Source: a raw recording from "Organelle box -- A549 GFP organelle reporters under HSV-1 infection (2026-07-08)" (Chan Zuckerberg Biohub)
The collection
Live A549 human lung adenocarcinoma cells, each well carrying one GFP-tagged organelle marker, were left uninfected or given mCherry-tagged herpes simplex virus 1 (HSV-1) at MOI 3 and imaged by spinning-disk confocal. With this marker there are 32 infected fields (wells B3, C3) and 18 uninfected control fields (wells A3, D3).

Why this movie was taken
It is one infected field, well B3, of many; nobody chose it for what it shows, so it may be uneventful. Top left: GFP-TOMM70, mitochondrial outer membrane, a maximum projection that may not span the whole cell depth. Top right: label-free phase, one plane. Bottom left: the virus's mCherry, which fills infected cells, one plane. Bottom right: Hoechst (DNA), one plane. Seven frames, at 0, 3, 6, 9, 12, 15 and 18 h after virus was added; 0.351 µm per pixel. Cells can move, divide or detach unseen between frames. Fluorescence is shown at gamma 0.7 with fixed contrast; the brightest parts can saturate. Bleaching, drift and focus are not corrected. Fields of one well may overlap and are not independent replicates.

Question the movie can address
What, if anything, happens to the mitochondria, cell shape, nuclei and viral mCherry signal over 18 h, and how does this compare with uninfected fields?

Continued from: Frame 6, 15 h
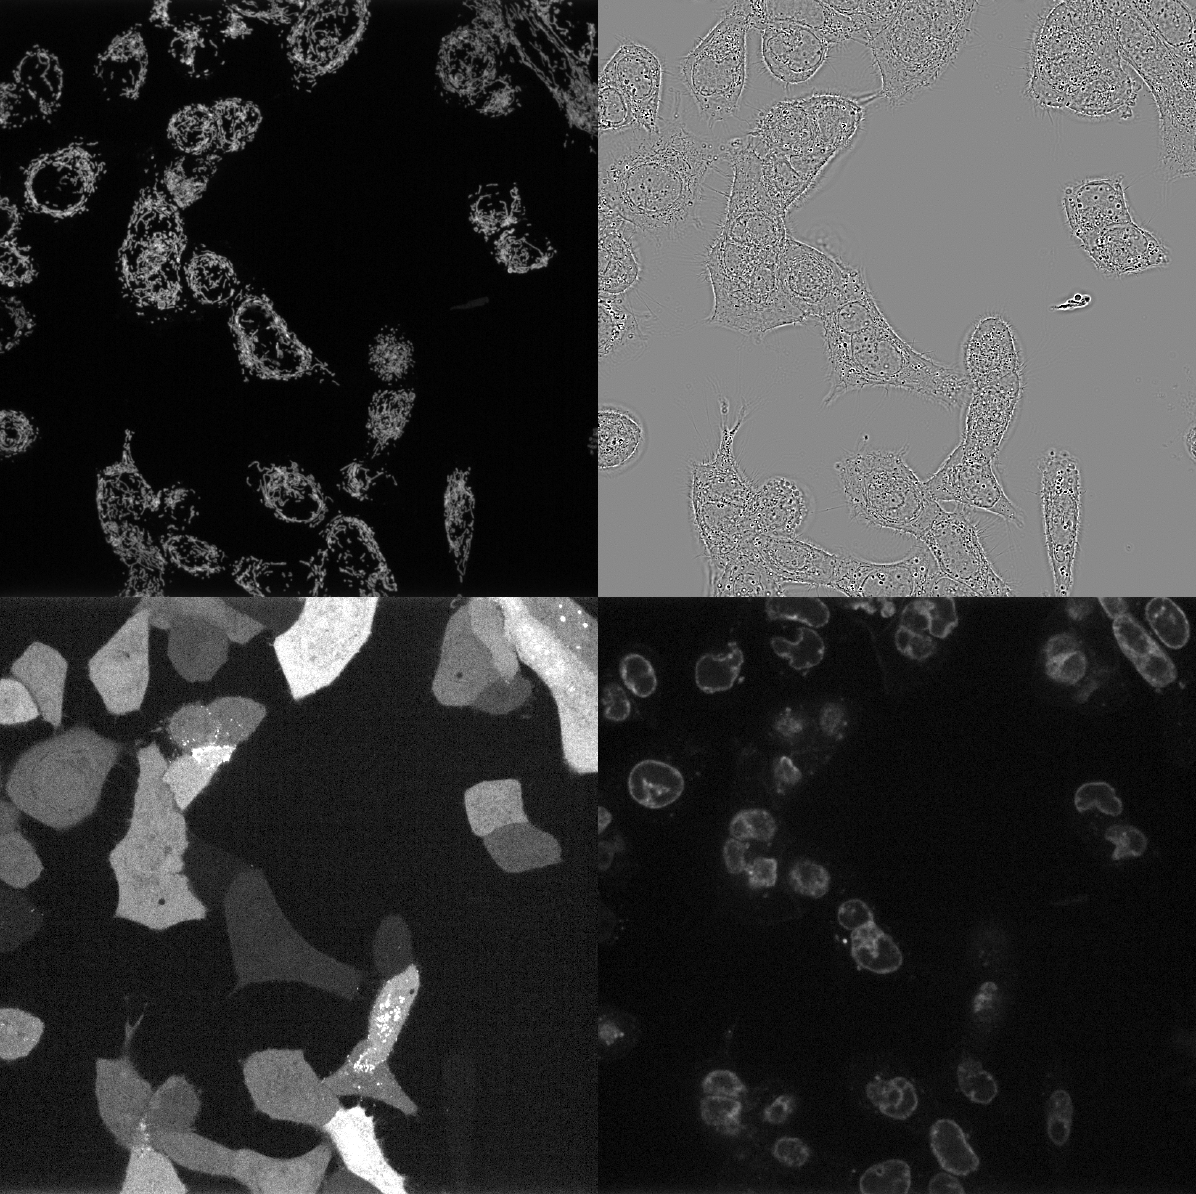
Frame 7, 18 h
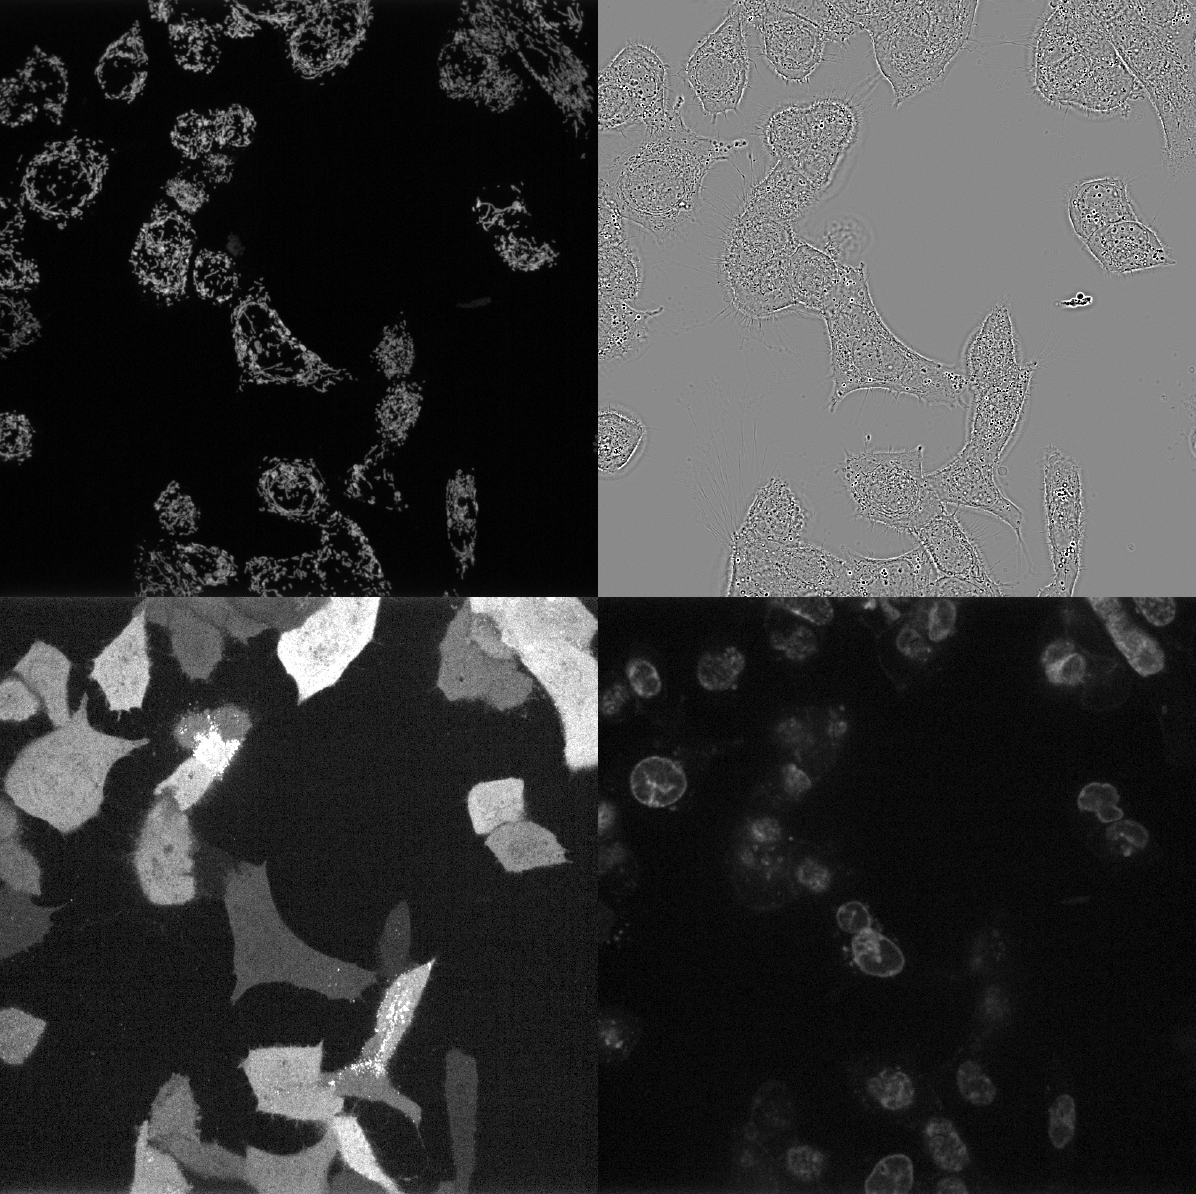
Reporter is now detectable in nearly every cell: the spindle-shaped cell, faint at 15 h, contains clear mCherry, while the broad left-edge cell and the lower cell of the isolated pair have brightened strongly. The bridged-nuclei cell and the small cell beside the suspected syncytium rise only slowly, so cells still run on different viral schedules.

Adhesion is failing in places. The suspected syncytium has drawn in its long upper arm and lower corners, leaving fine retraction fibres, and its blurred nuclei probably sit higher as it thickens. In the lower-left cluster, the star-shaped cell with two nuclei has vacated its footprint, leaving a fan of fibres; contraction or detachment could explain this. Most cells remain attached. Cells now cover about 47% of the field, down from 64% at 0 h, whereas every uninfected field examined gained cover and nuclei, so this retraction goes with infection.

Mitochondria are now mostly short pieces, and the far-side cell's long filaments also look more broken up, weakening the earlier case that strong expression spares them. Mean network length has fallen about 45% since 6 h, against 1–19% in four uninfected fields, so most of the shortening exceeds culture ageing. HSV-1 fragments mitochondria in other cells (PMC8609356). Puncta have accumulated in the upper cluster's brightest cell, probably reflecting continued lysosomal storage or aggregation.

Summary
HSV-1 enters A549 cells and commandeers their nuclei to make viral RNA, genomes and capsids; mCherry appears once viral gene expression is under way. At 0 h the cells were mostly spread, with short, dense mitochondria, smooth nuclei and no detectable reporter. By 3 h mitochondria had become longer tubules, and by 6 h cells had drawn into angular shapes and about a tenth of the cell area showed faint mCherry. At 9 h just over half did, at very different levels, and some Hoechst signal had moved to nuclear rims, as expected if viral replication compartments displace host chromatin. Two cells at 3–6 h, and then a three-nucleus group by 9 h, lost their borders and shared one mitochondrial network, so they may be small syncytia. From 12 to 18 h late cells switched on, the spindle-shaped cell last, and rimmed or indented nuclei became common. Mitochondria were increasingly short pieces, often ringing nuclei. Some cells contracted, leaving retraction fibres, while others respread and most stayed attached, so the field ended in asynchronous infection rather than wholesale death.

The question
MCherry rises from undetectable (0–3 h) through 11% of cell area (6 h) and 57% (9 h) to nearly universal but uneven (18 h); four uninfected fields stay at background. Cell cover falls from 64% to 47% of the field, and a second infected well falls likewise, while uninfected cells spread and multiply to fill more of their fields. Retraction therefore goes with infection or its inoculum, and it begins in cells without detectable reporter. Nuclei progress from textured chromatin to rims and dark interiors (9–18 h); a closely inspected uninfected field keeps textured nuclei and divides through 18 h. Mean mitochondrial network length rises about 45% by 3 h (about 30% in the second infected well, within 5% in controls), then falls about 45% from 6 to 18 h (1–19% in controls). TOMM70 and Hoechst dim in uninfected fields too, so their fading is at least partly bleaching or dye loss. With two infected and four control fields, viral and inoculum effects on the early changes cannot be separated.

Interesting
1. Mitochondria lengthen before any reporter is seen, then fragment. Other work reports both elongated, branched mitochondria (PMC9262197) and fragmentation (PMC8609356) in HSV-1 infection; this field shows one after the other. Confidence is good for the pattern and low for the cause; UV-inactivated virus and a mock inoculum in the same well layout would test it.

2. Nuclear remodelling and reporter onset coincide within the 3 h sampling: the left-edge and bridged-nuclei cells were negative at 9 h, both faintly positive with rimmed nuclei at 12 h, and changed further as mCherry rose. Which comes first is unresolved; staining for ICP4 and ICP8, imaging every few minutes, and a viral polymerase inhibitor would test this.

3. The three-nucleus territory kept fairly even mCherry and sharp borders, and the star-shaped pair had merged earlier, suggesting limited rather than spreading fusion. Confidence is moderate, because cells may overlap and both mergers fell between frames. Mixed cells carrying two membrane or cytosolic labels, with and without a glycoprotein B-deficient virus complemented for entry, would distinguish these.

4. Bright mCherry puncta accumulate in only some cells, from 9 h in the upper cluster and by 12 h in the lower one, and are essentially absent from uninfected fields. They could mark lysosomal storage, aggregates or engulfed debris; LAMP1 co-labelling, bafilomycin and a degradation-sensitive reporter would help.

